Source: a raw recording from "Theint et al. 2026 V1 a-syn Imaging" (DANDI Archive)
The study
Lewy body dementias involve alpha-synuclein aggregates in cortical neurons and impaired visual perception. The authors inject primary visual cortex (V1) of Thy1-jRGECO1a mice with alpha-synuclein pre-formed fibrils, which seed aggregates, or a control solution, then image awake mice through a cranial window over the following months.

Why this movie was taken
It is one of many recordings of spontaneous and visually evoked activity, not selected for what it shows. Awake, head-fixed mouse, black screen, 5 months after injection; fibrils or control is not stated. Upper layers of V1. Left: fluorescence of jRGECO1a, a red calcium indicator that brightens when neurons and their processes fire; it does not report aggregates. Right: same field, dF/F against each pixel's 30th percentile in this clip, 0% (black) to +60% (white), smoothed, dim pixels damped; faint flickering grain is photon noise. 150 frames, 0.4 s apart, 0 to 59.6 s, each averaging 4 raw frames (10 Hz); an excerpt of raw frames 1278-1877 of 3000. Pixels 1.1 µm. Rigidly aligned; motion in depth remains; bleaching not corrected. Orientation may be rotated or mirrored.

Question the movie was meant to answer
Which cells or processes in this field are spontaneously active without a visual stimulus, when, and how strongly?

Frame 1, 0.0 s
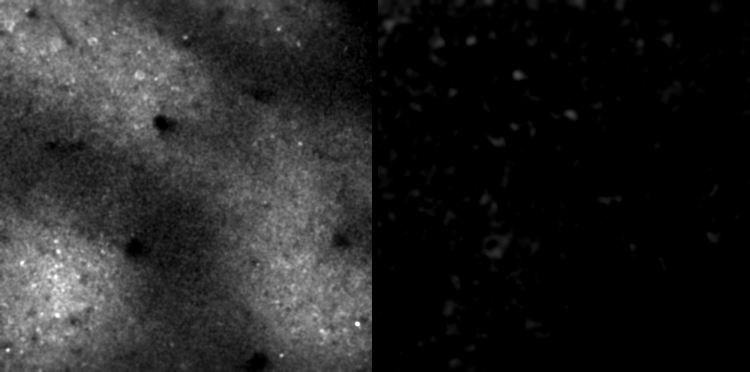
This is a living patch of upper-layer V1, where Thy1-driven jRGECO1a sits mainly in excitatory pyramidal neurons. When these cells fire, voltage-gated channels admit calcium, which also enters dendrites through synaptic NMDA receptors; the indicator binds it and brightens, typically rising within tens of milliseconds. In Thy1-jRGECO1a lines the signal halves in only about 110-180 ms (anaesthetised V1, PMC6181368), so in 0.4 s frames a burst may fill a single frame, and a signal that lasts longer suggests continued firing. Most of the resting signal comes from neuropil, a dense felt of dendrites and axons, with only a few small ring-like profiles that may be cell bodies with indicator-poor nuclei. The bright puncta are probably processes cut in cross-section or indicator accumulated in lysosomes, which is known in these lines (PMC6181368); they cannot be read as alpha-synuclein. Blood vessels lack indicator, so the sharp dark holes are probably vessels passing through the plane, and the broad dim bands probably shadows of pial vessels above.

With the screen black, any activity must come from ongoing cortical and thalamic input and the animal's arousal or movement, which is what the recording probes. At this moment the network is quiet, its diffuse signal about 6% below baseline: only scattered, soma-sized or smaller patches show weak dF/F, well below the 60% ceiling. A few compact spots could be weakly active cells or processes, but one frame cannot separate them from noise or motion in depth.

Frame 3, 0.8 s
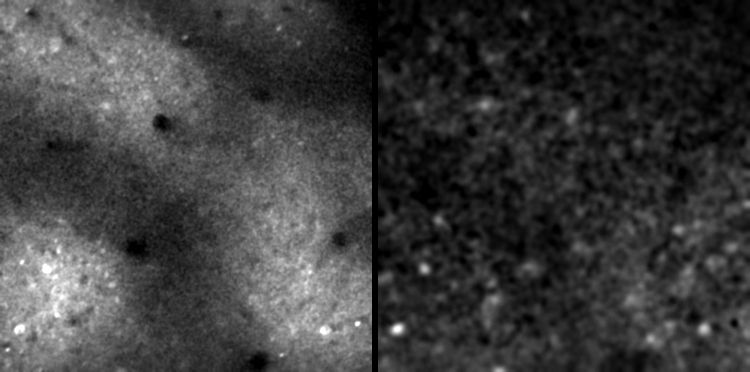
The network leaves its quiet state: within one 0.4 s step the neuropil gains a weak, widespread dF/F that stays up at 0.8 s, somewhat stronger on the side of the field away from the brightest neuropil patch. So broad a rise probably reflects many dendrites and axons receiving shared input, perhaps with a change in arousal, though a shift in depth could add to it.

Against this, a few compact sources stand out. One roughly soma-sized profile at the edge of the bright neuropil patch jumps close to the top of the scale at 0.4 s and is only slightly weaker at 0.8 s, as expected for a neuron firing a burst whose calcium is still being cleared. A second, near the opposite edge, strengthens over both steps, and a third inside the bright patch appears only by 0.8 s, so they are not in lockstep. Some change is motion: a resting ring profile fades and a steady punctum dims, suggesting the plane moved in depth.

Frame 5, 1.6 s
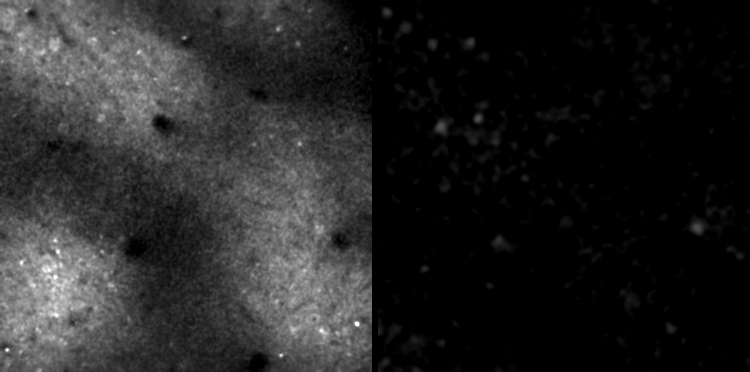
The patch has returned to a quiet state: the broad neuropil rise halves by 1.2 s, and by 1.6 s the diffuse signal is about 5% below baseline. Shared synaptic input probably subsided while dendrites and axons pumped calcium out, but resting puncta that had dimmed also recover, so some of this fall may come from the plane moving back.

The strongest compact source, at the edge of the brightest neuropil, weakens slightly at 0.8 s, loses about three quarters of its signal by 1.2 s and is nearly gone at 1.6 s, all at one fixed position. With a half-decay of 110-180 ms in Thy1-jRGECO1a lines (PMC6181368), a firing neuron should fade this fast once it stops. A burst lasting about two frames is therefore likely, although the depth shift over the same steps keeps it from being certain.

A soma-sized spot beside the side vessel, and another below it nearer the field's edge, are weak at 0.8 s, clearest at 1.2 s and still faintly raised at 1.6 s. They are probably weaker firing out of step with the strongest cell, though motion could contribute.

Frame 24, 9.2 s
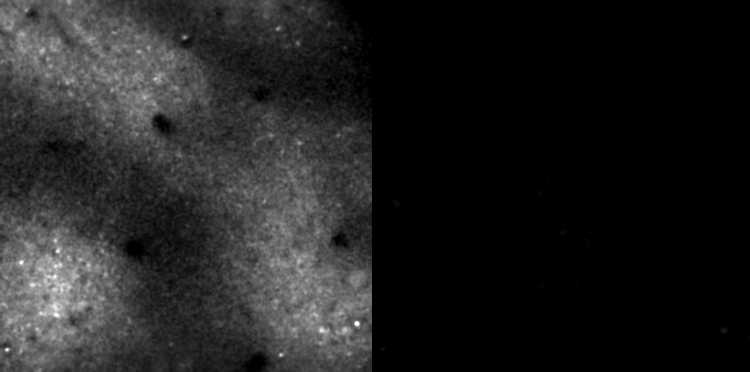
The network passes through a weak but prolonged activation, falls into lulls, and then one neuron fires twice. Diffuse dF/F stays 1-3% above baseline from 2.8 to 4.4 s. At 4.0 s three soma-sized sources stand out: the strongest, near the ceiling, lies below the upper bright neuropil, one sits beside the vessel bordering the brightest patch, and one inside that patch. All are weaker but present at 4.4 s, when a cell low in the opposite neuropil becomes a bright filled disc, then a faint ring one step later. These are probably neurons firing bursts; fading this quickly is normal for this fast indicator.

The diffuse signal then drops 13-15% below baseline at 4.8-5.2 s and about 11% at 6.4 and 9.2 s. The bright puncta and main vessels hold their brightness and place, so these are probably lulls in neuropil calcium rather than loss of focus, though a slight depth change cannot be excluded.

Between the lulls, a ring-shaped soma on the inner margin of the opposite neuropil reaches the ceiling at 7.6 s, nearly fades at 8.0 s and is strong again at 8.4 s as the neuropil rises about 7%. A cell firing two bursts, the second with shared input, is the likeliest reading.

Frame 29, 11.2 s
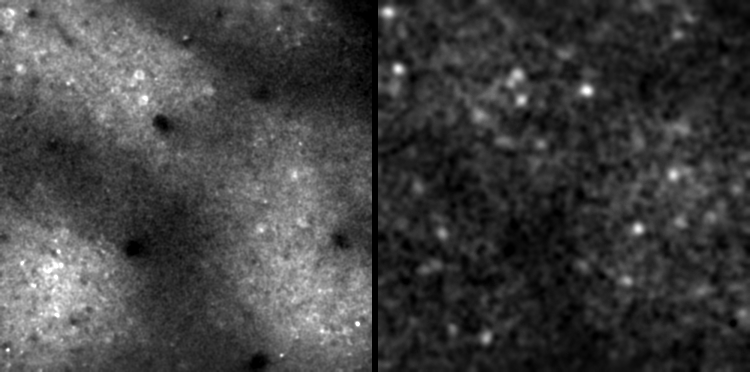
The network enters a coordinated activation, with more separate sources than in any earlier bout. The neuropil recovers from its 9.2 s lull by 9.6 s, runs about 5% above baseline at 10.0-10.4 s and reaches 10% at 11.2 s. At 10.8 s four compact sources appear in and beside the upper bright neuropil; by 11.2 s three persist, the one at its outer edge strengthening to near the ceiling, while the fourth fades. Several others join across the field, including two in the neuropil opposite the brightest patch.

Some sources match soma-sized rings or spots in the raw fluorescence, so they are probably pyramidal neurons recruited over about 0.8 s by shared excitatory drive. Persistence, staggered onset and the neuropil rise favour firing. A little motion may add to it, since the resting pattern matches slightly less well at 11.2 s, but at rest somata barely stand out from the neuropil, so rings would also appear simply because the cells became active.

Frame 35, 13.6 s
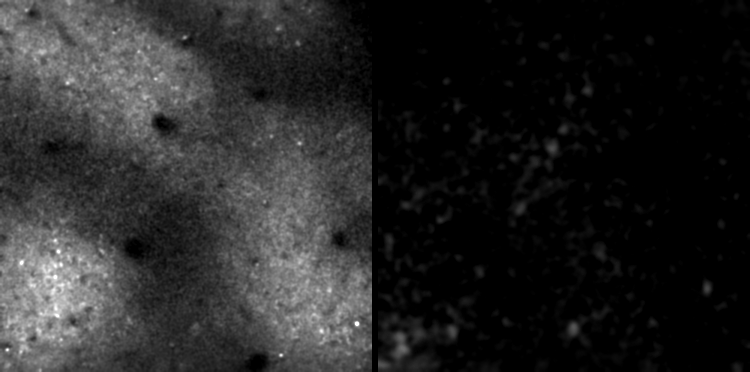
The activation continues with its active cells shifting across the patch. At 11.6 s the strong sources in the upper bright neuropil have weakened, while in the neuropil opposite the brightest patch one source stays high. A second there fades as a separate cell about 18 µm away lights up, and three more strengthen. Several match soma-sized rings in the raw fluorescence, so pyramidal neurons probably fired in overlapping, staggered bursts. Most have fallen by half at 12.0 s and are nearly gone by 12.4 s, apart from a ring-shaped soma on the inner margin that holds its level through 12.0 s, as with continued firing.

The neuropil stays about 7% above baseline through 12.4 s, outlasting most of the cells, so shared input probably continues while fewer somata fire. One soma-sized spot in the upper bright neuropil builds gradually from 12.0 s, peaks at 12.8 s and is weaker at 13.2 s, a good case for sustained firing.

By 13.6 s the diffuse signal has slipped about 3% below baseline. The resting pattern of puncta and vessels matches as well as before, so this is probably the end of shared drive and not a move of the plane.

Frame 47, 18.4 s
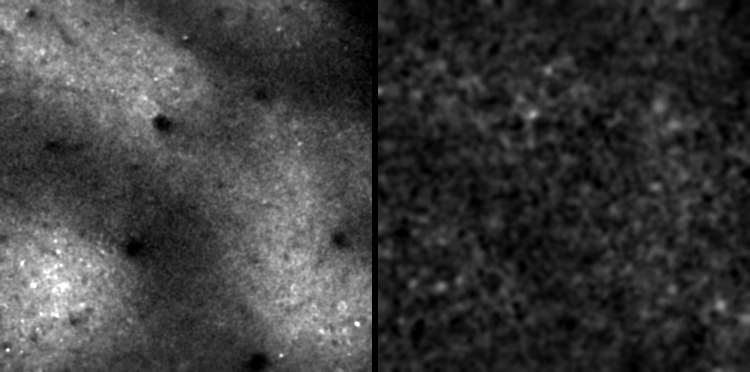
The patch drops into a lull and then resumes with isolated cells and small neuropil swings. The diffuse signal is about 12% below baseline at 14.0 s with no loss of resting structure, is back to 7% above by 14.8 s, hovers near baseline from 15.6 to 17.2 s and reaches 8% at 18.4 s. The swings involve all regions at once, as in V1 neuropil elsewhere, where ongoing fluctuations are highly coherent across the cortical surface (PMC5519560).

The cell in the upper neuropil that fired at 12.4-13.2 s nears the ceiling again at 14.8 s and decays through 15.2 and 15.6 s, probably a second burst. In the neuropil opposite the brightest patch, one source is raised at 14.4-14.8 s, near baseline by 15.6 s and strong at 17.6 s, so it probably fires twice. A spot near the upper vessel rises at 16.8 s, peaks near the ceiling at 17.2 s and halves at 17.6 s, a clear single-cell event. A soma-sized profile at the brightest patch's edge appears at 17.6 s and fades by 18.0 s. At 18.4 s the neuropil rise draws in only a few weak somata, including one beside the upper vessel.

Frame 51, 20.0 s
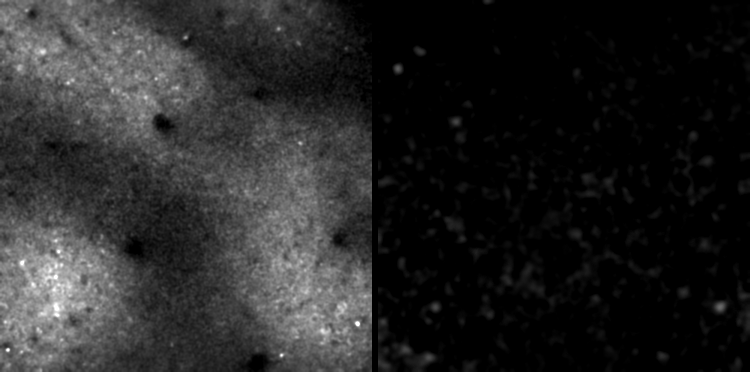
The patch's neuropil fluctuates and then drops abruptly, with few somata joining in. The diffuse signal falls from about 8% at 18.4 s to 2-4%, recovers to 6% at 19.6 s almost equally in all regions, and by 20.0 s is about 3% below baseline. The resting puncta and vessels still match, and a fall of this size within 0.4 s is within reach of an indicator that halves in 110-180 ms (PMC6181368), so shared neuropil activity probably subsided.

A few cells remain active. The source beside the upper vessel declines step by step over 18.4 to 19.6 s; that is slower than the indicator alone, so its firing probably tapered off. Spots in the upper bright neuropil and the brightest patch stand out at 19.6 s and are weak at 20.0 s, compatible with short bursts. One ring-shaped profile, probably a pyramidal soma near the field's edge low in the opposite neuropil, stays raised from 18.4 to 20.0 s, even in the lull, suggesting sustained low firing.

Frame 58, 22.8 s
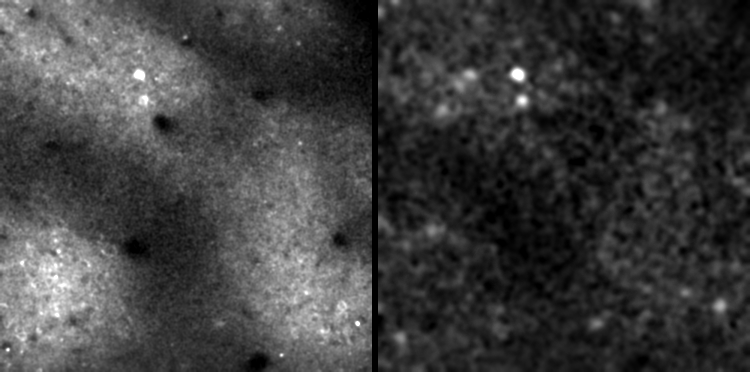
The upper bright neuropil begins a local burst of activity at 22.8 s, after the field recovers from a lull. At 20.4 s the diffuse signal is about 10% below baseline everywhere while puncta and vessels keep their places. It returns first outside the upper patch at 20.8 s and is field-wide, about 7%, by 21.2 s, when several sources also rise together in the neuropil opposite the brightest patch. The uneven recovery probably reflects regional differences in input, and the steady resting pattern gives no sign of tilt.

Within the upper patch, one compact source is raised at 21.6 and 22.0 s and weak by 22.4 s, compatible with a brief burst. At 22.8 s two soma-sized sources just above the upper vessel both reach the ceiling, about 30 µm apart, and both are bright in the raw fluorescence. The one nearer the vessel was weakly raised at 22.0 s, suggesting repeated firing. Fainter neighbours and locally raised neuropil suggest shared excitatory input to nearby pyramidal neurons. The ring-shaped soma near the opposite field edge also strengthens again.

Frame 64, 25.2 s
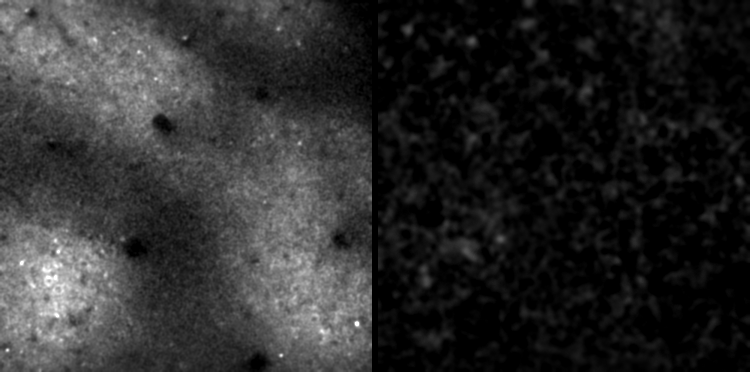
The local burst in the upper bright neuropil fades quickly, followed by weaker, scattered activity. Of the two cells above the upper vessel, the one farther from it is still strong at 23.2 s, so it probably kept firing. Its companion has lost about two thirds of its signal, the normal fall for this indicator after a single burst. A source at the brightest patch's upper edge strengthens from weak to strong at 23.2 s. By 23.6 s all have faded and the neuropil has dropped from 8% to 4%; the ring-shaped soma near the field's edge declines in step. The resting pattern is unchanged, so these look like true decays.

Activity then resumes sparsely. A soma-sized spot in the upper neuropil, bright in raw fluorescence, peaks at 24.4 s, is weaker at 24.8 s and faint at 25.2 s, a plausible burst. In the neuropil opposite the brightest patch, one source persists from 24.0 to 24.8 s, when several neighbours join it as the neuropil rises slightly, perhaps through shared input. By 25.2 s they are gone and the neuropil is at baseline, so this small local event has probably ended.

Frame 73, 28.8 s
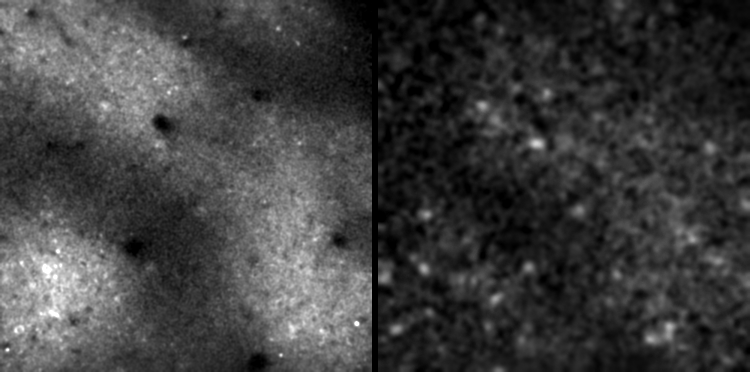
The network enters another field-wide activation by 28.8 s, after about three seconds of sparse, cell-by-cell activity. Neuropil dF/F sits slightly below baseline from 25.6 to 27.2 s, is only about 2% at 28.0 s, then rises to 9%, most in the neuropil opposite the brightest patch, while compact sources appear in all three bright regions. Many dendrites and axons probably receive shared input that pushes some pyramidal neurons to fire. The resting pattern also matches less well in this frame, so motion probably contributes.

Before this, one soma-sized cell at the outer edge of the upper neuropil is strong at 26.4 s, weak at 26.8 s, raised again at 27.2 s and faint by 27.6 s, probably two bursts during a neuropil lull. Another soma-sized source, beside the upper vessel, jumps to strong at 26.8 s, stays partly raised to 27.6 s, fades at 28.0 s and returns at 28.8 s, suggesting repeated firing. Both show that single neurons fire while the surrounding neuropil is quiet. The strongest source now lies just below that vessel, seen in one frame only.

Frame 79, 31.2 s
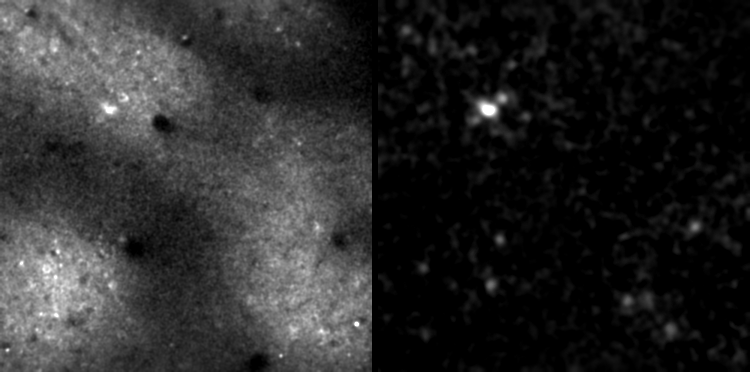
At least one neuron in the upper bright neuropil fires a strong burst at 31.2 s, while the rest of the network is near baseline. Beside the upper vessel, an elongated source reaches the ceiling within one step and brightens clearly in the raw fluorescence. It adjoins a site that has flickered since 28.8 s, so two touching cells may be involved. A separate ring just above it also rises, perhaps a neighbour sharing input. Steady puncta around the vessel keep their brightness, but the resting pattern matches a little less well throughout this stretch, so slight motion may have helped sharpen the ring.

The field-wide activation collapses from 9% to baseline by 29.2 s, and the strong source below the vessel falls to about a quarter. Both drops are within reach of an indicator that halves in 110-180 ms (PMC6181368), so a brief burst there remains plausible. Neuropil then rises again to about 7% at 30.4 s.

A soma-sized cell low in the opposite neuropil peaks near the ceiling at 30.4 s, weakens at 30.8 s and is faint at 31.2 s. A source at the brightest patch's edge stays raised from 29.6 s, suggesting repeated firing.

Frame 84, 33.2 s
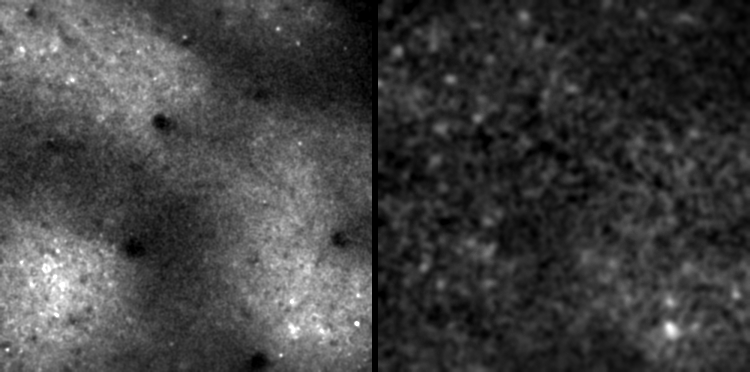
The neuron beside the upper vessel proves to be a genuine, prolonged source: it falls to about two thirds at 31.6 s and is still just visible at 32.0 s, while the diffuse signal sits 6% below baseline. It rises again at 32.4 and 32.8 s with the field still quiet at first, and fades at 33.2 s. Because the indicator halves within about 0.2 s, this outlasts a single burst, so the cell probably fired again. The ring beside it dims and returns in step, through shared input or a small focus change.

A small ring-shaped profile below that vessel, probably another soma, appears at 32.4 s, is stronger at 32.8 s and is faint at 33.2 s: a brief burst, or a cell crossing focus.

By 33.2 s dF/F fills the neuropil, about 10% on average and 14% in the neuropil opposite the brightest patch. Low in that neuropil the soma-sized source that peaked at 30.4 s jumps to the ceiling beside fainter neighbours. Shared input may be starting another bout, but the resting pattern still matches slightly less well than usual, so some motion may add to it.

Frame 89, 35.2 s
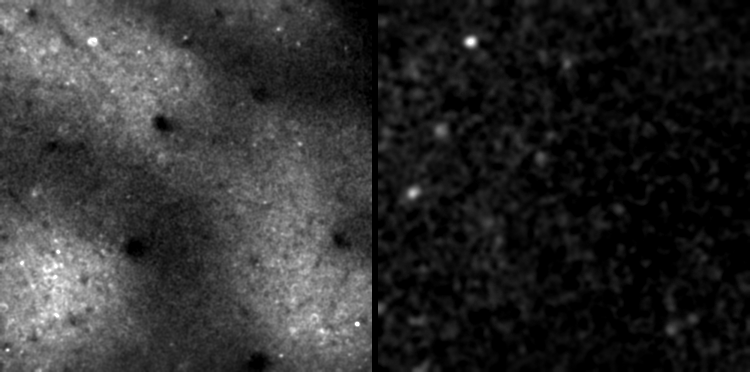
The shared activation of 33.2 s declines slowly, from 10% to about 5% by 34.8 s, while its focus moves from the opposite neuropil to the upper neuropil and single cells fire in turn. The source low in the opposite neuropil weakens through 35.2 s without vanishing, far slower than the indicator decays, so it probably keeps firing.

At 34.0 s the neuron beside the upper vessel reaches the ceiling again, with neuropil 11-13% up in and next to its own patch but only 2-5% elsewhere. It halves by 34.4 s and fades over the next two frames, a secure burst. The ring below the vessel also fires at 34.0 s and is mostly gone by 34.4 s, when a different cell nearby rises and then declines slowly.

The strongest case is a ring-shaped soma in the outer upper neuropil, probably a pyramidal neuron: it reaches the ceiling at 34.8 s and holds it at 35.2 s as the field quietens. Another ring, low in the opposite neuropil, is strong only at 34.8 s, a brief burst. At 35.2 s a further cell lights up between the upper and brightest patches. The resting pattern is particularly well matched at 35.2 s, so this quietening is not a loss of focus.

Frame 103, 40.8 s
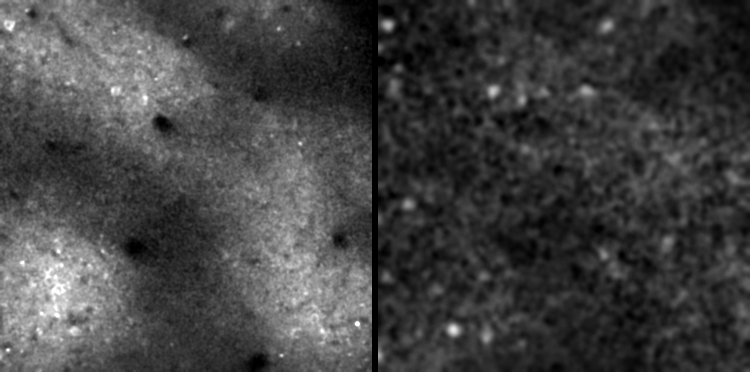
By 40.8 s the network has entered another broad activation, after several seconds of alternating rises and lulls. At 36.0 s the diffuse signal is 4% below baseline, and the ring-shaped soma at the outer upper neuropil has fallen by steps from the ceiling to a faint trace, as firing that tapers off would give. At 36.4 s a soma-sized cell in the opposite neuropil reaches the ceiling for one frame and decays over the next; at 36.8 s the neuropil rises about 10% in every region, with several modest cells, and is back at baseline by 37.2 s.

At 38.0 s the neuropil rises mainly in the upper patch, where the outer soma is raised again. At 38.4 s the opposite neuropil is 7% below baseline while the upper patch is 5% above; the resting pattern is unchanged, so the regions probably receive different input. A source at the brightest patch's edge holds through 38.8 and 39.2 s, a likely burst.

Neuropil dF/F then fills the field from 39.2 s. At 40.4 s a cell at the outer edge of the upper neuropil reaches the ceiling, and at 40.8 s, with neuropil at 11%, others join above the upper vessel, at the field's edges and below the brightest patch. The neuropil rise preceding the cells fits shared input recruiting pyramidal neurons.

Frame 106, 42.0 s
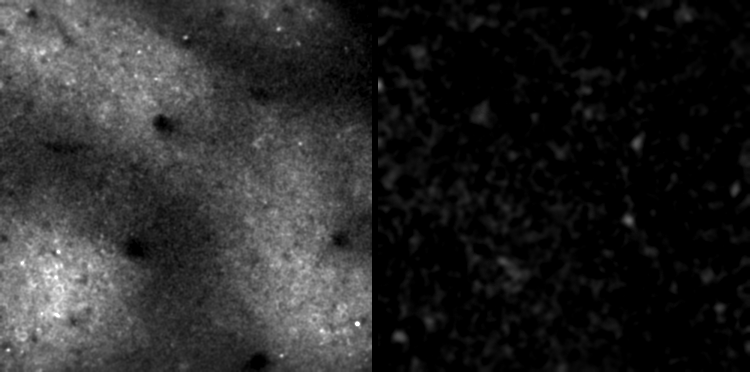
The broad activation of 40.8 s subsides over about a second, and the cells that joined it fade with it. By 41.2 s the strong source below the brightest patch has fallen to about a quarter and one above the upper vessel to half, while the cell at the outer edge of the upper neuropil declines over three frames. These are ordinary decay rates for this fast indicator, and the cells lose their ring outlines as they dim, so brief bursts are the likeliest reading. The neuropil falls from 11% to 8% and 5%, as shared input subsiding would allow.

Other cells fire later in the bout. A soma-sized source beside the upper vessel appears at 41.2 s, weakens at 41.6 s and is faint at 42.0 s. In the opposite neuropil, small sources persist in place for two or three frames, a few of them into 42.0 s. Paired cells at the outer upper neuropil are raised at 41.6 s. By 42.0 s the diffuse signal is just below baseline with the resting puncta and vessels well matched, so the bout has probably ended.

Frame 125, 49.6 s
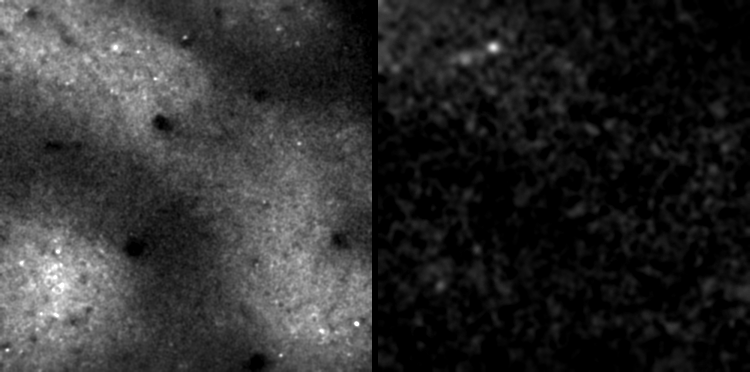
Single cells now fire one after another between short neuropil lulls. The diffuse signal is 9% below baseline at 42.4 s, about 6% below at 46.0 s and 7% below at 48.4 s, with modest rises between, strongest in the opposite neuropil at 44.4 s and about 7% overall at 47.6 s. The puncta and vessels match throughout, so the lulls are probably real.

At 45.2 s a soma-sized cell in the upper neuropil reaches the ceiling, and its decaying signal is still visible at 45.6 s, when a cell low in the opposite neuropil fires. At 47.6 s an isolated cell between the lower patches reaches the ceiling, and halves by the next frame. At 48.0 s a cell low in the opposite neuropil does so too, together with a weaker rise of the one that fired at 45.6 s, about 27 µm away; both leave only traces in the 48.4 s lull.

At 49.2 s a cell in the upper bright neuropil reaches the ceiling, and at 49.6 s a second, about 30 µm away, nears it while the first is still fading beside it. Adjacent pyramidal neurons firing in sequence, with slightly raised local neuropil, is the likeliest reading.

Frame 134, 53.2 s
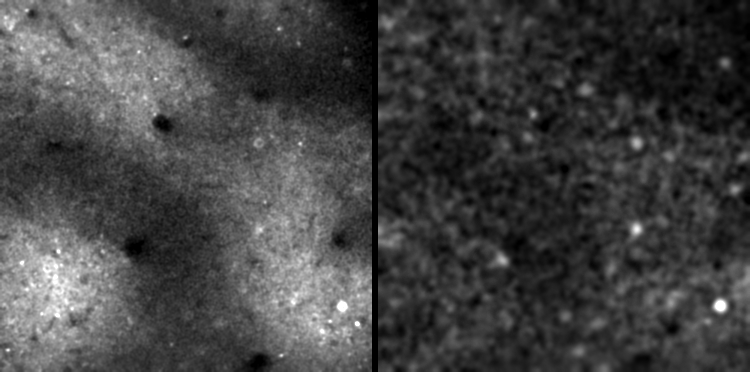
A pyramidal neuron low in the neuropil opposite the brightest patch probably fires a strong burst at 53.2 s. At 52.8 s its soma is already visible as a small ring, with weak dF/F; one step later the same site is at the ceiling and the ring has become a bright, filled disc. That sequence favours a large calcium rise over a cell simply entering focus, and the punctum next to it does not change. The neuropil rises broadly, to about 11%, and two other cells higher in the same neuropil light up, as shared input would allow; slight motion may add to this.

The upper-neuropil cell of 49.6 s halves by 50.0 s and is gone at 50.4 s, when the diffuse signal is 5% below baseline, so it decays as a brief burst should. Other upper-neuropil sources then change site between 50.8 and 52.8 s, probably different cells firing briefly in turn. A small source above the side vessel, near the field's edge, recurs from 50.8 s onward, strongest at 52.4 s, suggesting repeated firing.

